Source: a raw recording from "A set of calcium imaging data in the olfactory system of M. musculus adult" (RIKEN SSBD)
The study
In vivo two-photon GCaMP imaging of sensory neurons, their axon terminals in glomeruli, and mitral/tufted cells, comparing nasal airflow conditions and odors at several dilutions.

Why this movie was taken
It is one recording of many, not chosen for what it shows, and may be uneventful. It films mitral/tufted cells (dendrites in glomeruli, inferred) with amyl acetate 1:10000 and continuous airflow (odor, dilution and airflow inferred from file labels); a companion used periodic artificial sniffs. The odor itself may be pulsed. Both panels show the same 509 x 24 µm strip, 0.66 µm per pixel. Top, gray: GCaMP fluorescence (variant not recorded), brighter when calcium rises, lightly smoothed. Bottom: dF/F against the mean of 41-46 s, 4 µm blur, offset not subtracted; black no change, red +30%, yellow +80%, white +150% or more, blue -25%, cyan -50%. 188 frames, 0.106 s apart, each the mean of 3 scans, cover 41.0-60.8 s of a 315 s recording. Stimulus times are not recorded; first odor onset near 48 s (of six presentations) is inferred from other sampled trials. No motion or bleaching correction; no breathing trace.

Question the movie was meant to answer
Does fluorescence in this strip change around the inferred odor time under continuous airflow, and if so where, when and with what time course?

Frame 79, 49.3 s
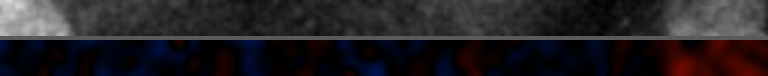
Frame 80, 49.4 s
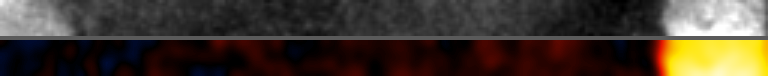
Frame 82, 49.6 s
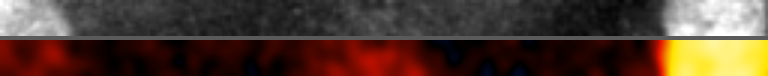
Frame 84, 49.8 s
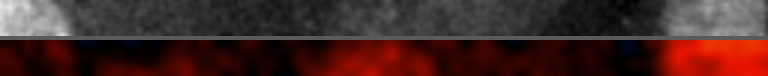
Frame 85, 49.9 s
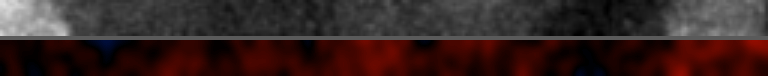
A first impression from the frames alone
Two equal synchronous bursts, a full reset, then slow tonic activity under continuous airflow. Seen: the far glomerulus rises steeply at 49.4 s and 50.1 s, about 0.74 s apart, with similar peaks, and returns to baseline after each. The third burst expected near 50.8-50.9 s does not come. Instead the signal ramps from 51.0 s to +30-34% by 51.8-52.3 s and fades by about 55.6 s. Because calcium clears within about half a second after a burst, the plateau needs continuing calcium entry. Known: external tufted cells can burst intrinsically, and breathing normally paces odor input. Inference: the mitral/tufted network changes from synchronous to asynchronous firing, or two input pulses are followed by a weaker, smoother input. Similar visible peaks argue against simple progressive run-down between the two bursts, although both reach the top of the scale, so modest run-down could be hidden.

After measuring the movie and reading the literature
Two bursts, pause, slow wave with either airflow
In two of two recordings, one spot in a mouse olfactory bulb flashed twice around the presumed odor time, went quiet, then glowed weakly for about four seconds, whether air flowed continuously or in artificial sniffs, so the pattern is not special to continuous airflow; its cause is untested.

The cause cannot be tested here: there is no odor, airflow or breathing trace, no axon-terminal movie of this strip, no no-odor control, and none of the other five presentations.

What is seen: one far glomerulus gives two calcium bursts at 49.48 and 50.22 s, returns to baseline after each, then rises slowly from about 51.0 s to a maximum near 52.2 s, fading by about 55.6 s. Never-clipped pixels and the tails match between bursts, but most pixels clip at both peaks, so equality is approximate.

The stress on continuous airflow fails. With artificial sniffs the same glomerulus gives two bursts (49.06, 49.69 s), a dip and a slow phase: 2 of 2 presentations. Equal bursts are 1 of 2, because the second periodic burst is 57% of the first. The dip is no deeper than an ordinary sniff trough, so it is a pause, not proven suppression.

The early drive is not private to one glomerulus: a second region about 230 µm away gives two peaks in 2 of 2 movies, without a slow phase above its pre-odor range. Two other regions do not copy the pattern, and the second region's first peak lags by 0.21 s in the continuous movie, so a single common pulse is not established. Shared sensory or delivery drive is favored over intrinsic bursting; what spaces the bursts by 0.74 s without a detected sniff rhythm is unexplained.

Slow-phase half-rise differs by only 0.05 s between movies, while the first burst differs by 0.42 s. Peak and fall come 0.25-0.45 s later in the continuous movie, with wide intervals, and a fit to the rise window alone prefers a 0.4 s lag. A fixed clock is therefore a lead only.

Ongoing calcium entry in the slow phase is a fair inference. Synchronous versus asynchronous firing cannot be read from neuropil. Weak sniff following persists in the periodic slow phase.

Processing could not make the pattern: averaging three scans (0.106 s) cannot create a 0.74 s interval or a four-second phase, the 4 µm blur is far smaller than the region, and the excerpt has a flat baseline. It could merge events within a frame, flatten peaks by clipping, and change dF/F size through the offset. The fixed start and end of the excerpt hide the other presentations.

Nearest known work is PMC8059884: adapting, facilitating, biphasic and tonic mitral/tufted glomerular signals; tufted phasic-tonic and occasional mitral offset responses are in PMC4219419. Only the exact sequence was not found. The source paper was not found. I read this as an ordinary multiphase odor response.

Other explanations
Probabilities overlap, since causes can combine.
1. Odor or airflow delivery gives two pulses ending near 50.4 s plus a weaker trailing input (about 35%). For: bursts in more than one region, similar slow-phase onset in both movies. Against: the mid region has no slow phase above its pre-odor range (continuous 0.032 against a maximum of 0.034; periodic -0.023), so trailing odor would have to act on the far glomerulus only. In the periodic movie the bursts are one sniff apart. Not testable without an odor trace.
2. Offset response or release from inhibition at odor end (about 20%). For: pause, then slow rise. Against: offset time unknown; a survey found no off responses in tufted cells and occasional ones in mitral cells.
3. Intrinsic external tufted bursting then desynchronization (about 10%). For: 0.74 s interval with no detected sniff rhythm before odor; the 0.21 s lag of the mid region's first peak argues against perfectly common drive. Against: two peaks in the mid region too; slow phase recurs with sniff pacing. Synchrony untested.
4. Residual breathing pacing the bursts (about 15%). Against: baseline sniff-frequency amplitude 0.005 and no clear spectral peak; a rhythm visible only with odor is not excluded.
5. Motion, focus, splicing, bleaching or processing (under 3%): local to one glomerulus, recurring in a second movie.

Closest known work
Nearest: PMC8059884 (opened at passages): glutamate and calcium in mitral/tufted glomeruli. Same: strongly adapting at higher concentration, slowly facilitating, biphasic (3.5% of glutamate pairs), tonic without respiratory coupling. Left as new: only the exact sequence (two bursts, reset, slow phase) in one glomerulus under two airflow modes; not found in the passages read.
PMC4219419 (opened at passages): tufted cells fast phasic then weaker tonic; mitral cells slow rise and decay, occasional off responses. Differs: cell signals, low-pass filtered.
PMC3578271 (opened at passages): juxtaglomerular offset responses to isoamyl acetate, proved by varying duration. Differs: interneurons.
PMC3027679 (opened at passages): continuous clean airflow gave no slow field rhythm in rat. Differs: no odor in that test.
PMC6597857 (opened at passages): prolonged excitation after one inhalation.
PMC3610170 (opened at passages): apparent offset responses can come from sniffing.

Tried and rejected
Rejected: duplicated or spliced frames and lateral motion; specificity to continuous airflow; ongoing sniff rhythm before odor, which the same fit finds clearly in the companion.
Inconclusive: saturation hiding run-down; separate dendritic sources within the far glomerulus (map correlations 0.58-0.85); fixed clock for the slow phase, where onset agrees but peak and fall do not settle it.
Withdrawn from my first draft: that slow-phase timing as a whole keeps its clock time, and that the dip is suppression.
Other signals: the dark gap shows bursts (mean +0.334) and a weak slow phase (0.090, above its pre-odor maximum 0.020) in the continuous movie but no slow phase in the periodic one (0.010); over a very low baseline this may be scattered light or out-of-focus signal. The left region falls to -0.089 in 51.2-53.6 s (pre-odor minimum -0.065) in the continuous movie only, unexplained.

